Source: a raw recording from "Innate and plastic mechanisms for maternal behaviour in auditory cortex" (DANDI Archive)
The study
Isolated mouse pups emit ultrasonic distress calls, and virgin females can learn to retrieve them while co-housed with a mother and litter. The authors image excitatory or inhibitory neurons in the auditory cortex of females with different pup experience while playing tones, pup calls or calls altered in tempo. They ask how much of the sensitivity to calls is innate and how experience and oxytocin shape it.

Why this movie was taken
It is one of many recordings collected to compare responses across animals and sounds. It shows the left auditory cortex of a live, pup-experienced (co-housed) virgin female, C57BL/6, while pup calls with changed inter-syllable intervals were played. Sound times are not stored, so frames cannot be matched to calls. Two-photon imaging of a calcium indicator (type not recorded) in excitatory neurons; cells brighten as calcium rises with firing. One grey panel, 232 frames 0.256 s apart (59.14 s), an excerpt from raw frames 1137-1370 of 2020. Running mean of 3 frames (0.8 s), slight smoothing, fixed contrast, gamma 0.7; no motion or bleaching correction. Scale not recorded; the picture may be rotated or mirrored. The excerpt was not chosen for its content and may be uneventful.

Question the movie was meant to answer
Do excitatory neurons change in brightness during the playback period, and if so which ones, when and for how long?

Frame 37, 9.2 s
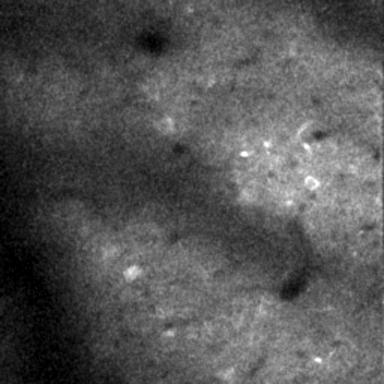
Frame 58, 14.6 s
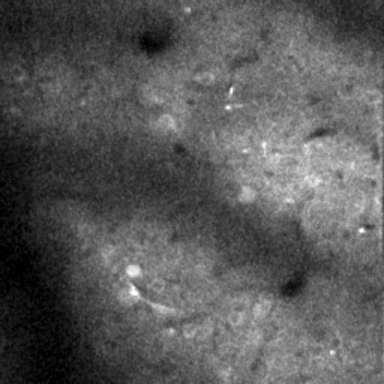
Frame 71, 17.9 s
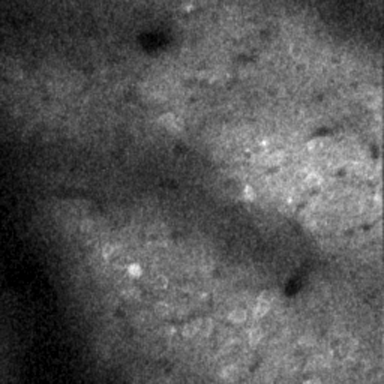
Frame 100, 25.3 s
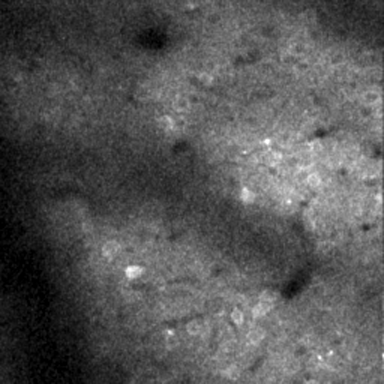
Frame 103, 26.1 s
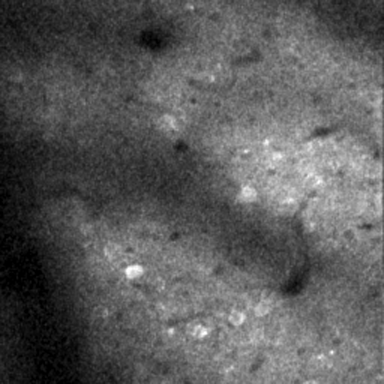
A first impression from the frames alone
The same three neurite profiles light up together twice, about 28 s apart. Seen: near 8.4 s and again near 37 s the curved process, the spot at its end and the separate punctum brighten together; the second event is stronger and lasts over a second. The nearby ring soma does not flare at 37.1 s. Inference: repeated co-activation of separated profiles suggests one arbor cut at three places, loaded by local dendritic spikes or by spikes of a cell whose soma is outside the plane. The notes treated the first event as ambiguous; the matching recurrence strengthens a calcium reading. A repeated depth excursion to the same plane is the main alternative.

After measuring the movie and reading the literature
Three neurite pieces flash together twice
Three small pieces of nerve fibre in a mouse's auditory cortex brightened together in both of two flashes, 28 seconds apart; they may well be parts of one neuron whose cell body is outside the picture, a familiar sight, but two flashes cannot prove that.

What this movie cannot show comes first: whether the three profiles belong to one neuron, what loaded them, and whether calls triggered them. There is no z-stack, sound log or full recording, and only two events.

What is seen is firm. In the neuropil above the vessel shadow, a curved process beside a capillary, a spot near its end, and a punctum some 55 pixels away brighten together near 8.7 s and again near 36.8 s: three of three profiles in two of two events. After registration, estimated dF/F reaches 0.25-0.34 and then 0.34-0.61, and each profile has its two largest values of the movie in these windows. Searching the whole field for anything bright in both events returns just these three; only 3% of random window pairs yield three or more. Outside the flashes the traces are essentially unrelated.

The chief worry was that the tissue moved twice to one depth. The second event speaks well against this: no displacement, and no change in inactive tissue beyond its usual scatter. The first is less clean. A 2-pixel shift and a small dip in background similarity accompany it, and the punctum carries some motion signal. Yet the brightening begins before the shift and fades while the tissue stays displaced. The same index catches a real jolt later, though the regression model of depth failed on one control punctum, so it is a partial test. The running mean blurs timing but cannot light three separate places; clipping makes amplitudes unusable.

I therefore read calcium transients, and think one arbor with an unseen soma the likeliest source, at about two in three. The process and spot almost join in a V, and neither of the two in-plane somata tested behaves like a parent. Against it, distinct cells in this field also fire together, and in a pup-naive mouse's movie widely separated patches, two of them soma-like, share two flashes without motion. Two shared flashes are thus not proof, especially for the distant punctum.

Similar shared flashes occur in all five other movies, though not sorted by cell part, and a second neurite group here does the same. The nearest work I opened traced sister dendrites in auditory cortex and found them typically co-active; visual cortex gives the same picture, and grouping disconnected segments by correlation is routine. The source paper could not be opened; its record mentions no neurites. What is left as new is one more untraced example. Its practical use is a caution against counting such pieces as independent cells.

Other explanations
1. Two or more co-driven cells (about 0.25).
For: distinct somata in this field correlate above 0.7 through one shared event (frames ~106-118); the naive movie has separate soma-like bodies sharing two; calls were played.
Against: here nothing outside the three profiles joins both events. Needs the sound log or more events; unavailable.
2. Depth excursion (about 0.08).
For: event 1 coincides with a ~2 px y shift from frame 35 and a similarity dip to 0.473, about 2 SD; the punctum has a motion component.
Against: brightening starts at frames 33-34, before the shift; in frames 42-58 the tissue stays displaced while profiles fall; event 2 has neither shift nor dip. 160 of 187 other frames resemble event 2 at least as well as event 1 does, with profiles at 0.15 or less; background PCs plus shifts predict at most 0.04. The similarity index does detect a real jolt (0.435, frames 174-183).
Limit: cross-validated, the PC model predicts one motion-sensitive soma (R2 0.68) but not the control punctum (-0.38) nor the profiles (0.00, -0.83, -1.20), so it is a partial test of depth only.
3. Local dendritic spike without somatic firing: a subset of the one-cell reading, not separable with the soma unseen.
4. In-plane parent soma. Ring soma silent in event 2; soma 238,316 rises slowly in event 2 but falls in event 1. Unlikely.
5. Processing. The 3-frame mean (0.8 s) widens flashes and hides lags below about 0.8 s but cannot light only three separate places; no duplicate frames. Clipping affects amplitude, not presence. Excerpting limits the count to two events and could make the recurrence look more exclusive than it is over 2020 raw frames.

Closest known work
Nearest, PMC9233502 (opened passages): layer 2/3 tuft dendrites in mouse auditory cortex; sister branches traced to one neuron typically share activity, with occasional single-branch events. Same area and kind of signal. Differs: traced identity, fear learning. New here: only another, untraced example during pup-call playback.
PMC6974354 (opened passages): layer 5 tuft branches of one V1 neuron in one field, r=0.92; another neuron's branch 0.13; branch-specific transients under 3%. Differs: sparse labelling, V1, many events.
PMC12121936 (opened passages): disconnected, distant ROIs of one neuron grouped by correlation, on hippocampal axons. Same inference.
PMC6664352 (opened passages): review; back-propagating spikes are one important dendritic calcium source, and inferring the electrical event is difficult.
PMC8979587: abstract opening only, not opened.

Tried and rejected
- Depth-return artefact: unlikely for event 2, less cleanly excluded for event 1.
- Duplicate frames: none.
- Chance coincidence: circular shifts and random window pairs.
- Extra members at 133,264, 160,227 and 330,142: none is bright in both events. Near 360-372,250 there are two different puncta, each sharing only one event.
- Soma 238,316 as parent: rejected.
- Amplitude ratios and conduction order: unusable.
- A first, stricter detector missed the punctum; a lower threshold found all three pairs.
- Two shared flashes as proof of one cell: rejected by the naive movie.

